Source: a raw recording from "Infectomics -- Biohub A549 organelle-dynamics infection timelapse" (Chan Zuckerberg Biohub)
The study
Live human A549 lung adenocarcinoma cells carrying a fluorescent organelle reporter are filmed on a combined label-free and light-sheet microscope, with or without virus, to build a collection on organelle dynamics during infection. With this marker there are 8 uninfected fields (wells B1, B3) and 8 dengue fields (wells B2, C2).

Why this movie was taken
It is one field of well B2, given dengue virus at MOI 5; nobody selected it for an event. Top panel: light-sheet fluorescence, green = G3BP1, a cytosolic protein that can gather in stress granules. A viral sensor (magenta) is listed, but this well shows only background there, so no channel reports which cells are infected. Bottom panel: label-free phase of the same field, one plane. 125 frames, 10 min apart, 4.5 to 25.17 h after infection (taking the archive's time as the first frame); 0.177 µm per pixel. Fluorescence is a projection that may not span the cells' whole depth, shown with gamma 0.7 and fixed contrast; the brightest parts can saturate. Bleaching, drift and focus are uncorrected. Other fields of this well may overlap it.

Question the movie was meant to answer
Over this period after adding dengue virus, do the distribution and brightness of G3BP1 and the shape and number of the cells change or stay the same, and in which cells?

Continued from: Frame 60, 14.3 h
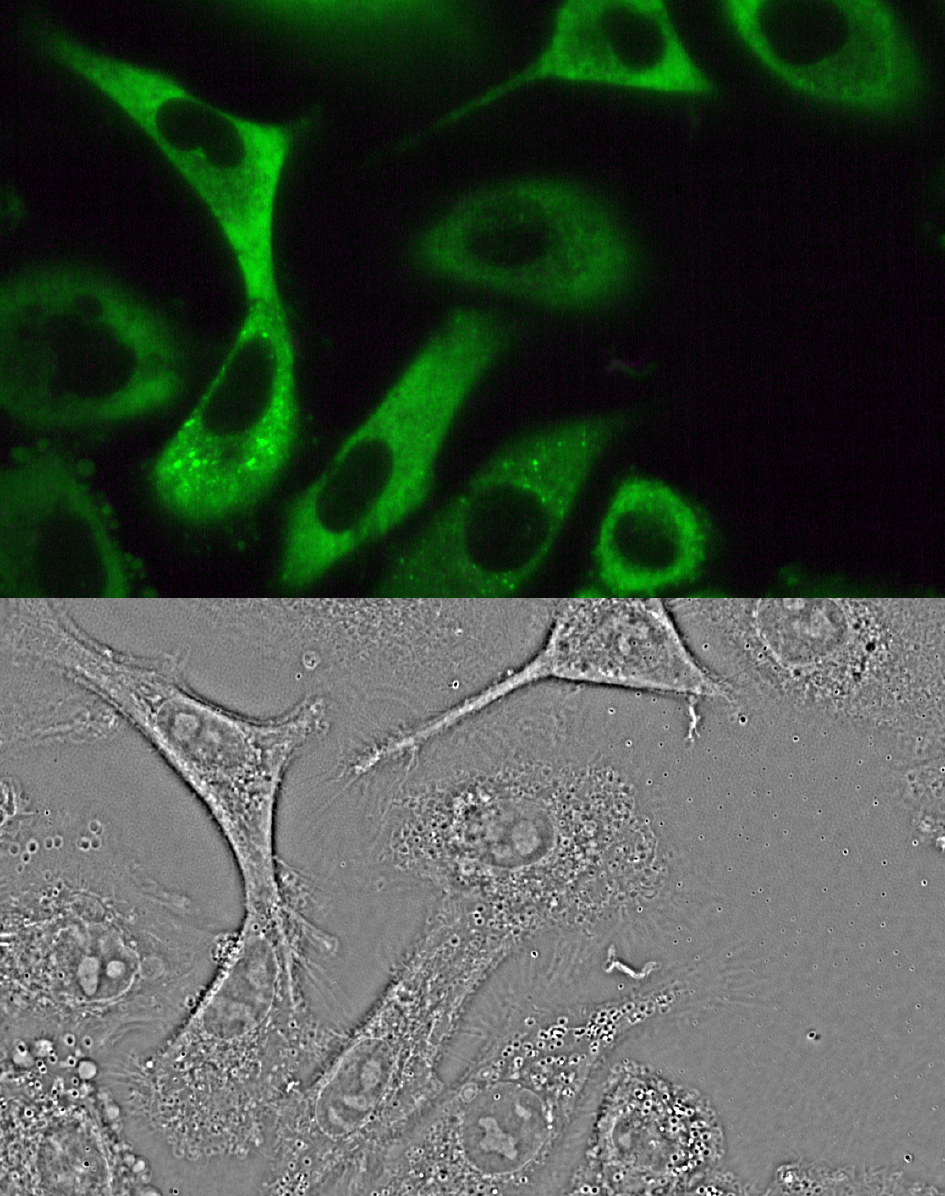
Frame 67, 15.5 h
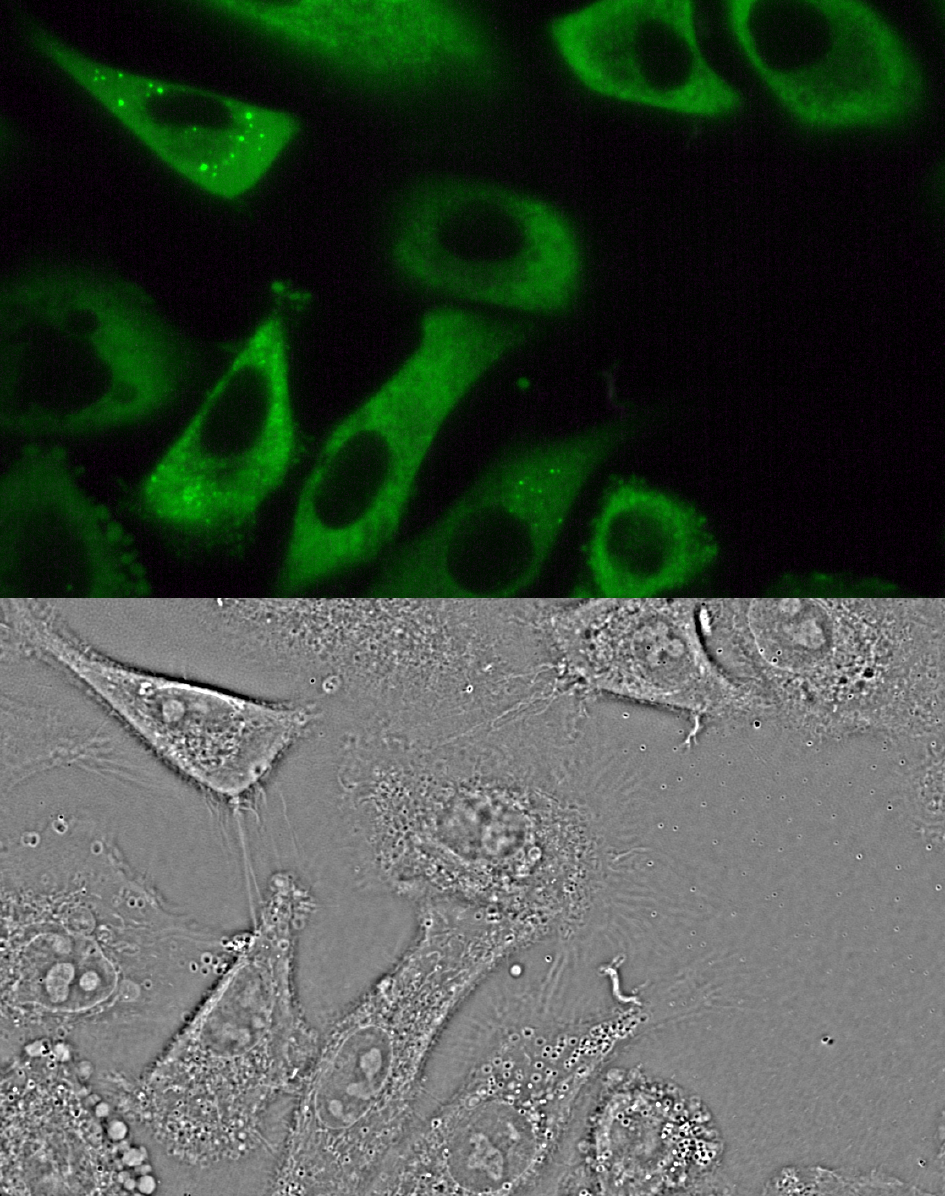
The upper-left cell enters a second round of stress granule assembly, about four hours after its first dissolved. Its G3BP1 is smooth at 14.3 h, forms fine puncta by 14.5 h and many small foci by 14.7 h; by 15.2–15.5 h these are fewer and larger, as fusion or growth of some at the expense of others would produce. Recurrence suggests a persistent stress source, such as fluctuating PKR–eIF2α signalling opposed by GADD34, and weakens a single passing stress. Infection remains unmarked.

The left younger sister's granules thin out by 15.5 h as its cytosol smooths, but some bright foci remain, so dissolution is under way and its episode has already lasted about three hours. The lower older sister's foci peak near 14.5 h, then dwindle to a cluster beside the nucleus, so its dissolution is probably under way too.

The upper-left cell also thins and withdraws its link to the left sister, leaving retraction fibres. The spindle-shaped cell snaps in its tail by 14.5–14.7 h, probably after adhesion release, and becomes compact.

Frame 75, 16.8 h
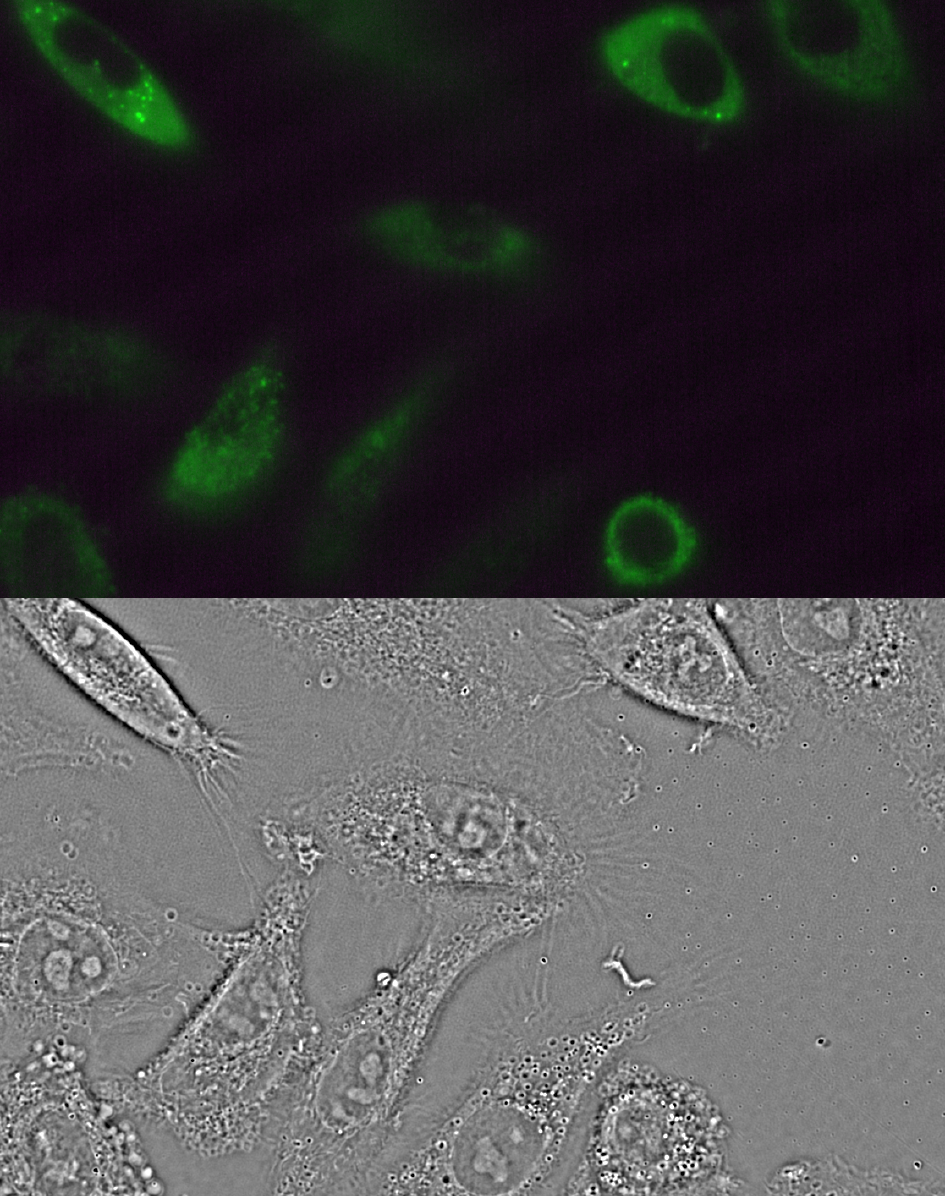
The spindle-shaped cell, now compact and triangular at the upper right, is assembling stress granules for the first time: its cytosol is smooth through 16.2 h, then holds scattered bright G3BP1 foci by 16.3–16.7 h. Stalled translation releasing mRNA is again likely. Its neighbour at the upper right edge is the cell that responded at 11 h, and it stays diffuse, so a past episode does not bring the two into step. The blebbing corner cell also gains bright foci at 16.0 h, inside its cytoplasm as well as near the margin. This suggests a living cell that can still respond. Infection is unmarked in all of them.

The upper-left cell's second episode persists beyond two hours, longer than its first, while it pulls in its broad corner and becomes narrow, trailing retraction fibres, consistent with adhesion release under actomyosin tension. The lower older sister loses its last foci by 16.0 h, completing dissolution.

In the left younger sister, the last granules fade by about 16.3 h, while G3BP1 beads still crowd its tip and margins. These match surface blebs in phase, so cytosol-filled blebs are likelier than granules. The post-mitotic cell stays unspread.

The sudden field-wide G3BP1 dimming at 16.8 h reflects a focus shift, since cell shapes in phase barely change; reduced foci then do not establish dissolution.

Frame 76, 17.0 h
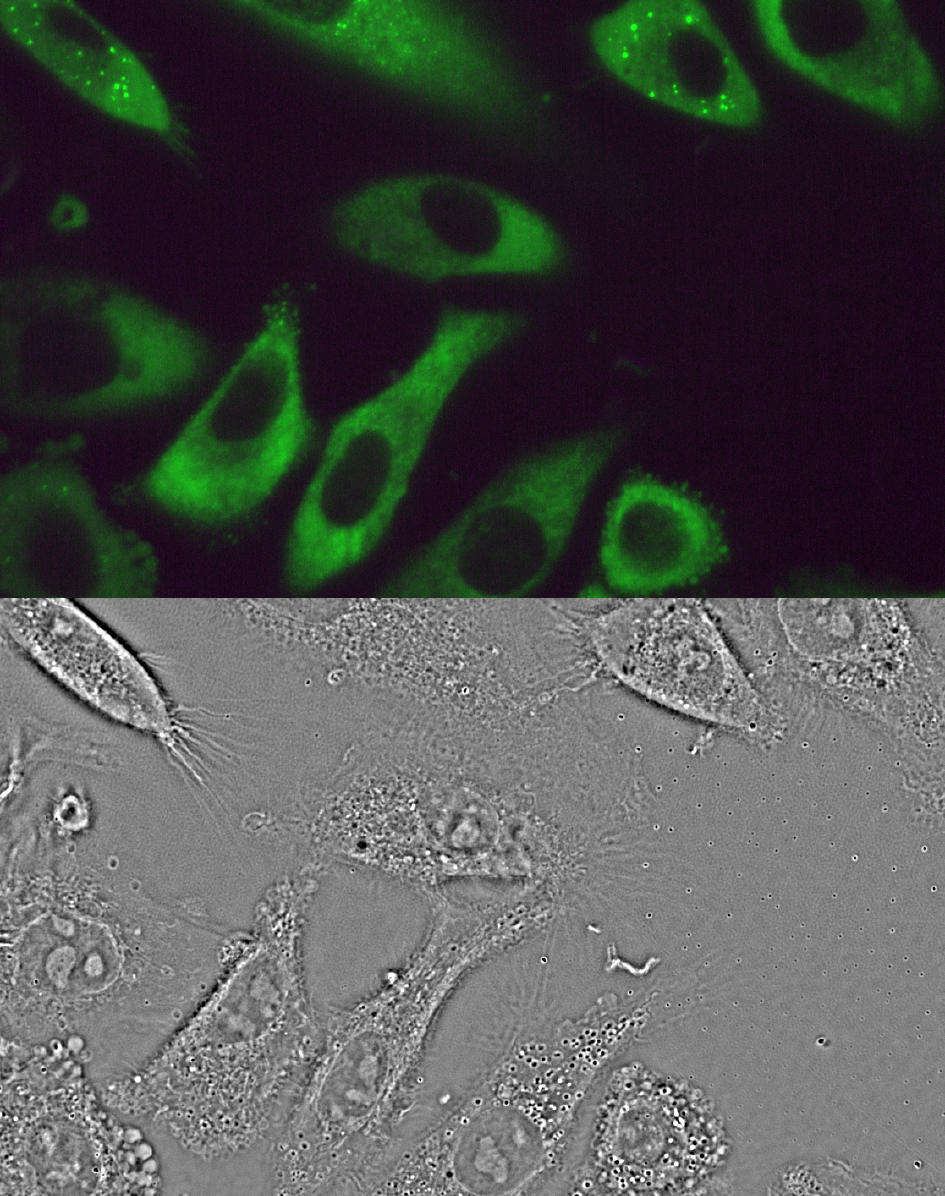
The return of focus shows that the stress response is still confined to particular cells. The upper-left cell, now over two hours into its second episode, and the compact spindle-shaped cell at the upper right both keep bright, discrete G3BP1 foci, so the dimming at 16.8 h did not mark dissolution; in both, translation is probably still restrained. The large cell at the top edge also has fine puncta beside its nucleus. These may be an early or small granule response, but the preceding blur hides their onset.

The left younger sister, its granules gone, has smooth cytosol with beads only at its tip and margins, which strengthens the bleb interpretation. The unspread post-mitotic cell has similar marginal beads around an intact, G3BP1-excluding nucleus.

The upper-left cell pulls its rear further in, leaving a fan of retraction fibres, as expected from actomyosin tension against remaining adhesions. Near the leftmost cell, a G3BP1-ringed refractile body appears, possibly a curled ruffle or macropinocytic cup, though a detached fragment is possible.

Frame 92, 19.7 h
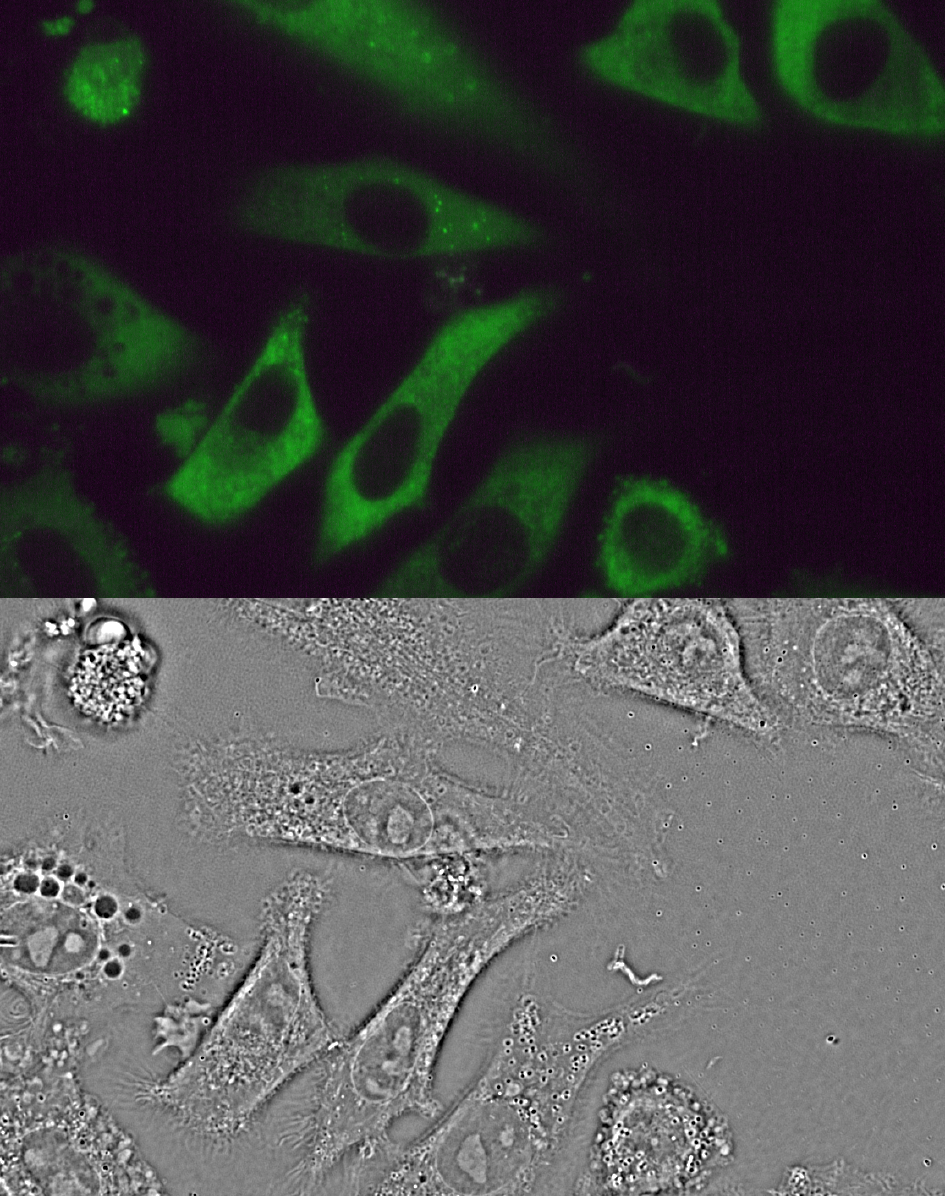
The upper-left cell collapses within one 10-min interval, nearly four hours into its second stress episode. At 18.3 h it is a tapering, attached cell with bright G3BP1 foci; at 18.5 h only straight retraction fibres run from its former tip back to a rounded, blebbed body, which is in full view by 18.8 h with a large bleb and fragments by 19.7 h. The fibres tie this body to the same cell. Apoptotic contraction is likely and prolonged stress may have tipped it, but infection is unmarked. The body's bright specks may be blebs rather than granules.

Stress granules remain asynchronous elsewhere. The compact spindle-shaped cell largely loses its foci by 18.3–18.7 h, suggesting translation restarts. The top-edge cell's puncta become bright foci, supporting a granule response. The upper older sister assembles fine puncta for the first time at 18.8 h, within 10 min; these become fewer and brighter by 19.2 h, consistent with fusion or growth.

The leftmost cell fills with vacuoles from 17.2 h. The curled, ringed ruffle at its margin gives way to a round vacuole near the nucleus, and another ring inside a ruffle at 18.3 h is followed at 18.5 h by a new vacuole nearby. The vacuoles exclude G3BP1, are dark in phase and reach 2–3 µm, so macropinocytosis is the likeliest source, though swollen endosomes remain possible. The post-mitotic cell remains unspread.

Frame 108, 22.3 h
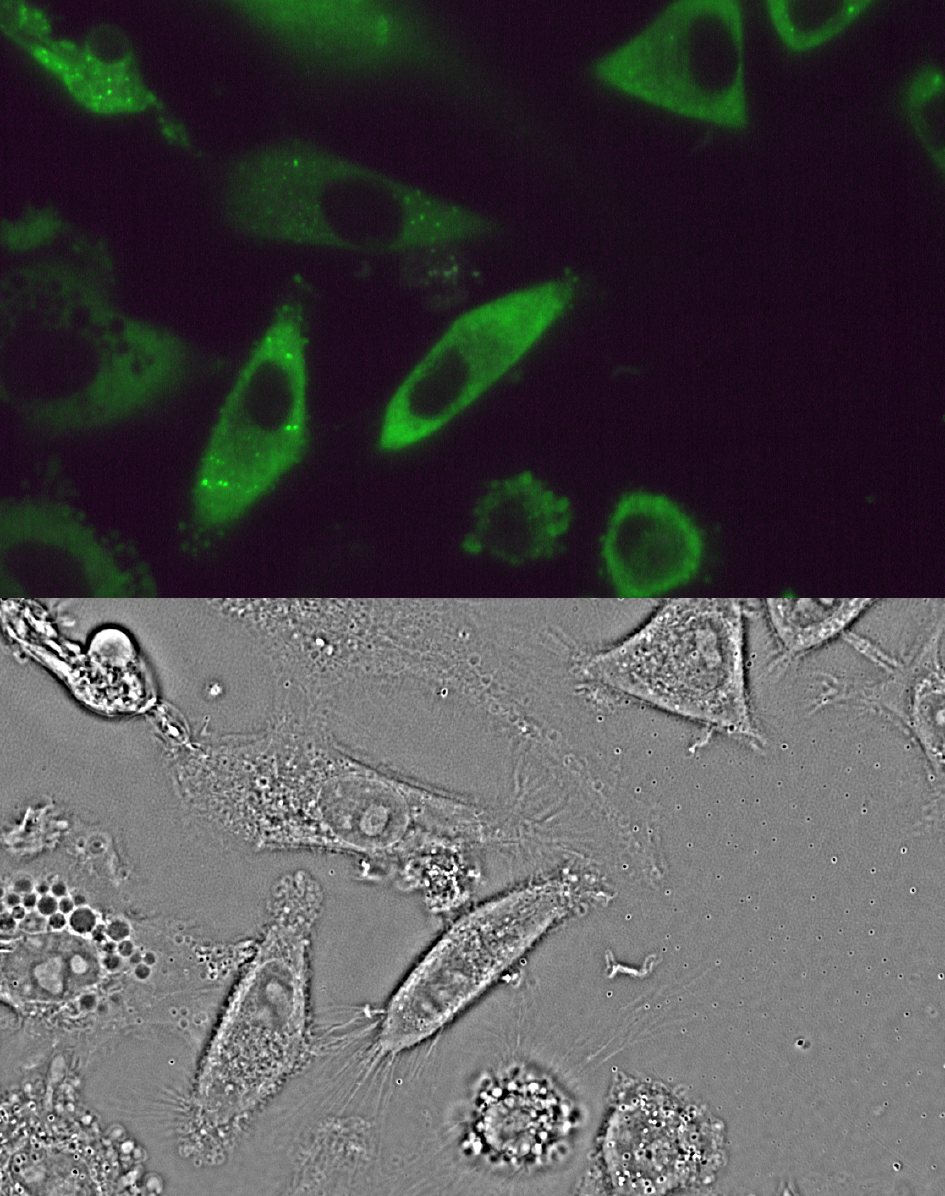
The left younger sister now assembles stress granules for a second time, six hours after its first episode faded. Its cytosol is smooth through 21.8 h, a few foci appear at 22.0 h, and bright ones lie deep in the cytoplasm by 22.3 h, unlike its marginal blebs. The upper older sister's puncta also wax and wane: they thin out from about 20.3 h and return across the cytoplasm by 22.3 h. Renewed stalling of translation is likely in both, though infection remains unmarked.

The upper right edge cell, which dissolved its granules by 12.2 h, divides. It rounds at 20.3 h as G3BP1 enters its nuclear region, a chromosome band lies across it at 20.5–20.7 h, and it splits at 20.8 h; by 21.2 h both daughters exclude G3BP1 from nuclei, and a thin bridge joins them at 21.5 h. An earlier stress episode therefore did not stop it cycling.

The lower older sister shows a few faint foci at 20.3–20.7 h, is smooth and spread at 21.8 h, and by 22.0 h is a rounded, heavily blebbed body. This 10-min collapse resembles the upper-left cell's, so apoptotic contraction is likelier than mitotic rounding.

The upper-left cell's body does not respread. It stays small and densely granular, trailing beaded strands toward the upper older sister; retained G3BP1 shows only that its membrane has not fully leaked. The leftmost cell's vacuoles multiply into a packed cluster.

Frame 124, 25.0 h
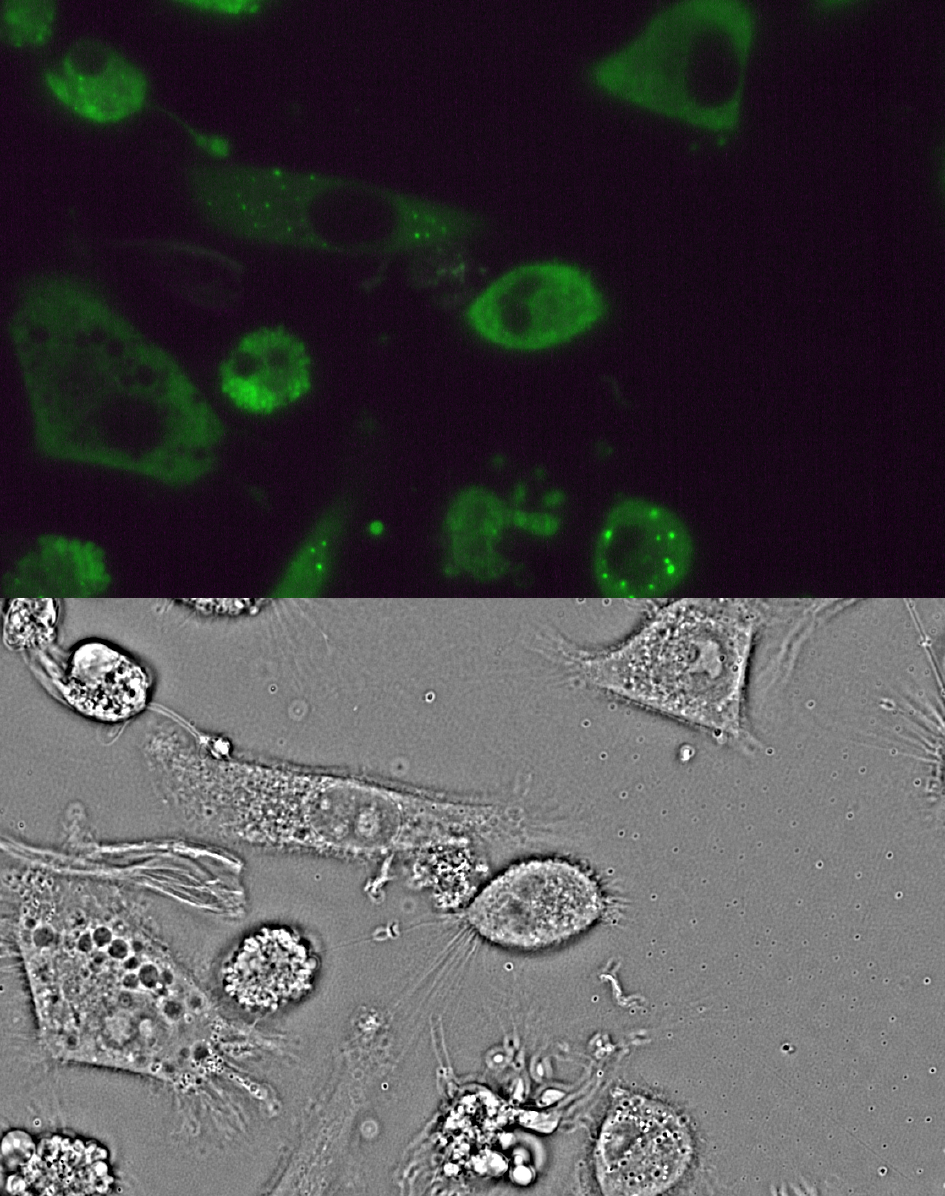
Cells here are now collapsing, and stress granule assembly does not always reverse first. The left younger sister still holds a few G3BP1 foci at 22.8 h and keeps its shape at 23.0 h, then by 23.2 h is a tightly blebbed ball that has not respread by 25.0 h. Caspase-driven actomyosin contraction is likely. The lower older sister, already rounded, sprouts elongated blebs by 24.2 h and breaks into dim lobes and fragments by 25.0 h, which favours apoptosis over mitosis. The lower-left corner cell, which again shows G3BP1 foci at about 23.0–23.3 h, contracts into a blebbed mass by 24.2 h.

Granules alone do not predict collapse: the upper older sister keeps its renewed puncta while staying spread with an intact nucleus. The round post-mitotic cell newly assembles granules, sparse by 23.7 h and large by 24.5–25.0 h, and a spread cell entering from the lower edge carries discrete foci by 24.5 h. The right younger sister shows a second, weak set of fine puncta at 22.7–23.3 h, then smooth cytosol as it shortens onto retraction fibres; its nucleus persists, and mitotic rounding and early death both remain possible.

The leftmost cell spreads into the space left by its collapsed neighbour, with its many vacuoles strung through the cytoplasm. Dengue is a plausible cause of these deaths, but infection remains unmarked.

